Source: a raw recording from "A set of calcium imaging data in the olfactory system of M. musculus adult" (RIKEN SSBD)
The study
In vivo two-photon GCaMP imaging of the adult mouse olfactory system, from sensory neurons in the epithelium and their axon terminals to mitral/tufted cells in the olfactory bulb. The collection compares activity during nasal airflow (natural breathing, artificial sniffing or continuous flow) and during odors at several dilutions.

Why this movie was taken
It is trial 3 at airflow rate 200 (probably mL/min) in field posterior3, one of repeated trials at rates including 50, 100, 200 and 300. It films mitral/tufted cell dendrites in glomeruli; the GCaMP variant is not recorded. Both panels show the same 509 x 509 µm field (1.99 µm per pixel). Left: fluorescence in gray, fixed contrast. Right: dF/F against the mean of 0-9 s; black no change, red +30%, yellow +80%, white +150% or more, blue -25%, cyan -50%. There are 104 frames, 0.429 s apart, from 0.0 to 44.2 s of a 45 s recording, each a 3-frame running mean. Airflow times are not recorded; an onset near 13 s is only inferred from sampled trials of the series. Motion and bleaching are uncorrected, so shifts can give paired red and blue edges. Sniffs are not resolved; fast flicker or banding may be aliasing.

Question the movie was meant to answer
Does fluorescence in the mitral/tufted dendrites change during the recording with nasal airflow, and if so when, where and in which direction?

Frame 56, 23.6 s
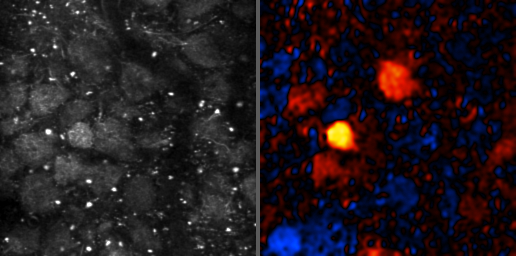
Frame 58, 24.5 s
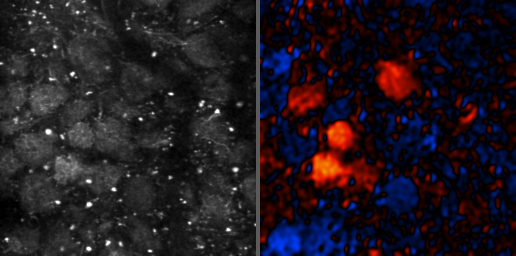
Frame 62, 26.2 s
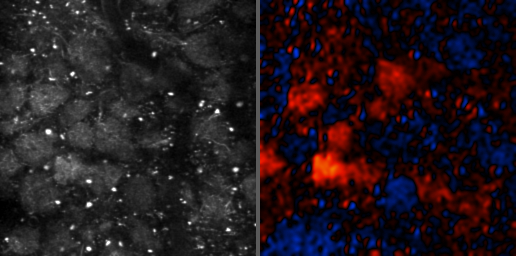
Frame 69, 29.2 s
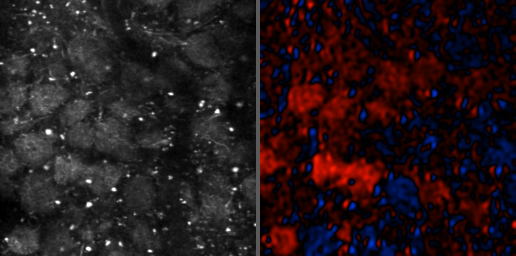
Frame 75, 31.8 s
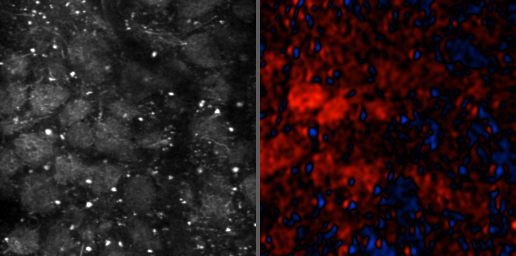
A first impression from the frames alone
Offset-preferring glomerulus, with activity that appears later in a row of neighbours. Frames: the glomerulus below the leader stays weak during the sustained phase. It rises as the shared excitation drops (23.6-24.9 s) to about +50%. At 24.5-26.2 s its left part dominates; by 28.8-29.2 s the mid-field neighbour is nearly as strong, and weak lower-right tufts are raised too. The notes report the same rise in repeat trials, also at rate 50 where the leader was already nearly quiet. Established: mitral/tufted cells can respond at stimulus offset. Inference: an offset response to falling airflow, with either different offset latencies or lateral recruitment along the row. A dendritic response tuned to the end of airflow is not explained by the background.

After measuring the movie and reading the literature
One smell-map spot responds when airflow stops
In this mouse's olfactory bulb, one unit of the smell map stays near its resting level through the later part of an air puff to the nose and then lights up about 10.5 seconds after the puff began, just as other units switch off, in all seven recordings at four flow rates; that this marks the end of the airflow is inferred, because the stimulus times were not recorded.

What cannot be tested comes first. No movie varies flow duration and no valve, pressure or breathing trace exists, so 'offset' is read from other glomeruli switching off, and the cause is unknown. A no-airflow control is not listed.

What is seen is clear. At about 13 s many glomeruli brighten, and some stay bright for ten seconds. The glomerulus just below the brightest one gives a small blip (+0.18), sits at baseline at 18-22 s (+0.02), and rises to +0.73 as the sustained ones fall. The step is 0.53-0.77 in 7 of 7 movies, at four rates, against 0.15 for the largest pre-stimulus change in the field. One of these movies was identified only by list order, and all share one field. Puncta change by at most 1.4% and the adjacent glomerulus moves the opposite way. The 3-frame averaging shifts edges by about a frame but cannot make a response lasting seconds.

The size does not grow with flow rate, whereas the leader's drop goes from 0.41 at 50 to 2.11 at 300 (single trials at 50, 100 and 300). An apparent inverse trend is largely a field-wide step at 50 and 100; after subtracting it the response is about 0.55-0.72 at every rate. This, and the lack of visible suppression during flow (p = 0.35), argue against simple release from the leader. They do not exclude inhibition from elsewhere: several of the weaker late risers are below baseline during flow, one strongly (-0.26 to -0.40). A residual volatile or valve event is equally open.

Recruitment along a row is not supported. On average the right-hand neighbour (24.55 s) and lower-right tuft (24.83 s) lag the main glomerulus (23.96 s). But the neighbour is near noise in 3 of 7 trials, it and the tuft swap order in 3 of 7, a left-edge glomerulus on the other side rises at 24.33 s on average and precedes the main one in one trial, and a bottom region precedes it at 50. Scattered, slower post-flow rises fit better.

OFF responses are known. The nearest paper opened, PMC3578271, reports them to odors in 2% of responding glomerular regions, with OFF cells tracking stimulus duration. PMC13066794 describes OFF ensembles in mitral/tufted dendrites after odors. PMC3027679 shows that airflow alone alters mitral/tufted activity. What is left as new is such a response to presumed air alone in one glomerulus, not growing from 50 to 300. The likely source paper, Iwata and colleagues 2017, could not be read and may show it. I call it a reproducible new case of a known kind, of moderate interest.

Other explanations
1. Release from inhibition or rebound: 0.25 as main cause. Against: mean level during flow is not below baseline (7 trials -0.04 to +0.06, t-test p = 0.35), and step does not scale with the leader's drop (r = -0.72). For: inhibition of a tuft held up by excitation would be invisible; a lower-left glomerulus is at -0.26 to -0.40 during flow and later overshoots, and several of the weaker late risers are mildly below baseline during flow (about -0.05 to -0.15). So return or rebound is plausible for those.
2. Residual or back-diffusing volatile, or valve/pressure transient at shut-off: 0.3. For: near invariance with rate. Not testable here.
3. Fixed-delay onset response: 0.05-0.1. Against: coincides with the fall of others. Not excluded, since duration is constant.
4. Lateral recruitment along a row: 0.07. Against: left-edge glomerulus on the other side rises at 24.33 s, before the right-hand neighbour in 4 of 7 trials; neighbour and LR1 swap order in 3 of 7 (one by only 0.02 s); the bottom region precedes the main glomerulus at 50.
5. Artefact (motion, focus, bleed-through, display): 0.02. Puncta change at most 1.4%, adjacent glomeruli have opposite sign, drift about 0.7 px.

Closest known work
Nearest: PMC3578271 (opened). Same: mouse bulb, two-photon calcium; OFF responses in 2% of 91 responding glomerular regions, and OFF cells followed offset over three stimulus durations. Differs: odor, synthetic dyes, no flow series.
PMC13066794 (opened in passages). Same: M/T dendrite GCaMP across glomeruli, ON and OFF ensembles nearly exclusive, release from inhibition suggested. Differs: odors.
PMC3027679 (opened in passages). Same: deodorized nasal airflow and flow rates, rat M/T units (12 of 45 air-sensitive). Differs: no offset excitation in the passages read.
PMC13116878 (opened in passages): airflow shapes basal glomerular map; no offset response in those passages.
PMC8059884 (passages): diverse glutamate input timing with odors. PMC8127944 (passages): plumes; offset periods excluded.
Left as new: such a response to presumed air alone, in one glomerulus, with size not growing over 50-300.

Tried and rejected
Spread along the row: order not reproducible and the opposite side also rises. Simple disinhibition by the leader: no positive scaling, no visible suppression. A weak inverse trend with flow rate (r = -0.80), which I reported earlier: largely a field-wide step at 50 and 100, gone after field subtraction. Motion/focus: puncta stable. LR2: late rise too small and inconsistent. Processing: the 3-frame mean blurs edges by about one frame and cannot create a rise lasting several seconds; gray and dF/F views agree; the dF/F baseline is before the stimulus.

